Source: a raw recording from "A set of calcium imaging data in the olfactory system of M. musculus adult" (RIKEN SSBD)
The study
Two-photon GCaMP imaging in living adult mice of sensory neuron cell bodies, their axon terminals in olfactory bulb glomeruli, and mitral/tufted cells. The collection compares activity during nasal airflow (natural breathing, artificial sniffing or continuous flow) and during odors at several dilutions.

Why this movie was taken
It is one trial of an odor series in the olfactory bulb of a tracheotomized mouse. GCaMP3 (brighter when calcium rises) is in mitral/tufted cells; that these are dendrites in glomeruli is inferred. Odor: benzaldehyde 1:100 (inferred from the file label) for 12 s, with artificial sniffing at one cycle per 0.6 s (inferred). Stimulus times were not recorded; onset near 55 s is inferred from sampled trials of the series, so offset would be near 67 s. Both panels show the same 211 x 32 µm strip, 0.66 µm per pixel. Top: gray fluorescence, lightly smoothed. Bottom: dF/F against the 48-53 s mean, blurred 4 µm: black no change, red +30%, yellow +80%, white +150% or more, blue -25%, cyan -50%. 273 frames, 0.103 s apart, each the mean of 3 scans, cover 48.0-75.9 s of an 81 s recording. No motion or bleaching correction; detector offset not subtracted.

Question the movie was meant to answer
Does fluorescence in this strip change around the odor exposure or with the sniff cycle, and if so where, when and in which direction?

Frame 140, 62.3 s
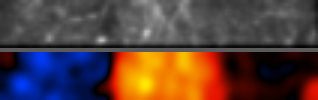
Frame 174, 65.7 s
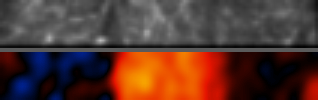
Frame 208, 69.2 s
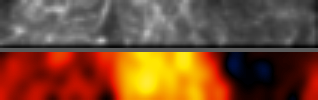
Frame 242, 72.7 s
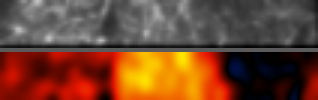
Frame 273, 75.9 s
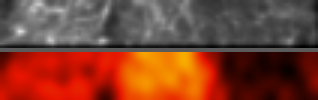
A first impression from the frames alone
Odor-period calcium persists about 8 s after offset but loses its sniff modulation. Seen: during odor the middle dendrites pulse about 8-9% either way around 45-55%. After the 67.2 s step they hold 60-70% with swings of only 1-2%, while the left territory still pulses at the sniff period. The level far outlasts GCaMP3 decay, and the tuft had crested near 90%, so the sensor was not at its ceiling. Inference: the tuft switches from phasic, sniff-driven input to a tonic state. Candidates are self-sustaining excitation within the glomerulus (dendritic glutamate, gap junctions, mGluR1 current), tonic firing of sensory neurons with odor held in mucus, or depolarization that prevents phasic spiking. A short-term trace in one glomerulus with a changed temporal code would be unusual.

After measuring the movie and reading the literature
Odor response steps up at offset, then stays
In one small patch of one mouse's smell centre, calcium pulsed with every artificial sniff while an odor was on; when the odor should have ended it rose further and stayed high for over 8 seconds with little pulsing, in all four trials examined.

Cause is untested: odor was not measured, terminals were not imaged, and no blank or other dilution is available. All four trials share one field, so this is one glomerulus.

The strip holds three territories, taken to be glomeruli filled with mitral/tufted dendrites. The question is what the middle one does when a 12 s benzaldehyde exposure ends.

The observation holds in 4 of 4 trials. In the main movie, during odor the middle territory sits near +85% and pulses at the sniff rate with amplitude 0.15. After about 67.2 s it holds +105 to +120%, and the sniff component falls to 0.014. The left territory still pulses at 0.11.

Three details change the picture. First, the signal steps upward at offset, 11.9-12.0 s after onset in every trial although onset jitters by 0.6 s; 12 s is the stated exposure. Second, before odor this territory barely follows sniffing (0.007-0.017), so losing the rhythm returns it to clean-air behavior and is not by itself a new code. Third, the rhythm fades over several seconds, and a weak residue stands above off-frequency fits in 2 of 4.

Could the processing produce this? The strip averages three scans per frame (0.103 s), which samples a 0.6 s cycle well, and the left territory shows it throughout. No bleaching correction was made, but bleaching would lower, not raise, the signal. Early in the odor, at a similar level, pulses were 0.18-0.20, so the sensor was neither saturated nor too slow. In-plane shift across the step was at most 0.55 px, and the right territory fell slightly rather than rose. Axial focus is unmeasured. The clip stops near 76 s of 81 s, so the end of the plateau is unseen.

What remains is a tonic post-odor excitation. Odor dissolved in mucus with tonic sensory firing is the simplest candidate at this dose. The left territory, suppressed during odor, rebounds, which suggests release from inhibition or adaptation and may explain the step; but it follows later, and the right one does not rebound. Excitation sustained within the bulb stays possible.

The record carries no paper text, and the probable source paper was not reachable. The nearest paper opened found on-plus-off responses in 28 of 500 mitral/tufted glomerular measurements, and complex dynamics absent from input. Glutamate onto these dendrites can be tonic or sniff-linked and can outlast odor. Papers titled for persistent mitral discharge and an odor afterimage could not be read. What I did not find is the combination: a step up at offset with reduced sniff locking, beside a neighbor that keeps it.

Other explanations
1. Lingering or still-delivered odor (about 50% as source of the plateau). FOR: 1:100 is a high dose (inference); residual pulsing fades over seconds after offset; R, the earliest and strongest responder, stays silent and begins to rise 19.8-20.3 s after onset in 4 of 4, as might happen if it recovers while odor clears. That rise could equally be an unrecorded flow event or movement. AGAINST: odor renewed by each sniff should pulse M as before, so the source would have to be a non-pulsed reservoir such as mucus.

2. Self-sustaining bulb excitation (about 20%). FOR: tonic level outlasts sensor decay. AGAINST: no terminal imaging or pharmacology; nothing in the pixels separates it from rival 1.

3. Release of odor-phase inhibition or adaptation (contributes to the step; alone about 15%). FOR: L and M both rise at offset. AGAINST: M was at baseline before odor, so release alone does not explain +100%; R does not rise.

4. Depolarization block of phasic spiking (under 10%). AGAINST: pulses of 0.18-0.20 coexisted with the same mean level early in odor.

5. Sensor saturation, slow decay, motion or processing (under 5%). AGAINST: matched-level test, R decay, shift at most 0.55 px across the step, 4 of 4 with jittered onset. Axial focus cannot be measured, but would have to lift M, lift L later and leave R almost unchanged.

6. Weak antiphase sniff inhibition of M after offset: M phase relative to L is about +95 degrees against -98 during odor, consistency 0.91 over four trials, but above the off-frequency 95th percentile in only 2 of 4. R after offset has a similar phase (88-132 degrees), so small sniff-locked movement or scattered light is as likely.

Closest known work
Nearest opened: PMC8474650 (passages). Mouse mitral/tufted glomeruli by two-photon imaging: 438/500 measurements return to baseline after odor, 28/500 have both on and off responses, and the complex dynamics were not seen in the input. Same: on plus off response in output glomeruli. Left as new: fall in sniff lock at offset together with a plateau of at least 8 s; the passages read do not describe either.

PMC8059884 (passages opened): glutamate onto mitral/tufted dendrites can be inhalation-linked or tonic, and prolonged increases can return slowly to baseline after offset; the tonic component can grow with concentration. Differs: input glutamate, 2-4 s odor; the passages read do not show one glomerulus switching at offset.

PMC4219419 (passages opened): 15 s odor; mitral cells occasionally show off responses, tufted cells adapt and showed none. Differs: cell bodies.

PMC6597857 (passage opened): mitral responses to one inhalation can outlast sensory input.

PMC3578271 (passages opened): off responses in juxtaglomerular cells.

Not opened: Matsumoto 2009 'Odor-induced persistent discharge of mitral cells in the mouse olfactory bulb' and Patterson 2013 'persist as an odor afterimage' (PMC3761593, not in open collection). Known here only by titles in a reference list; by title these are the nearest precedents and may remove the novelty.

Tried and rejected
Sensor ceiling: rejected by matched-level comparison. Sniffing stopped: rejected, L keeps 1.67 Hz. In-plane motion: at most 0.55 px across the step. ROI choice: 32 of 32 column-by-trial tests agree. Same dendrites carry odor and plateau: weakened, because baseline brightness predicts much of both maps. Complete and immediate loss of modulation: rejected, it fades over seconds and a weak residue remains in 2 of 4. Late rise of R at about 20 s: 4 of 4 but at the clip end, not interpretable.

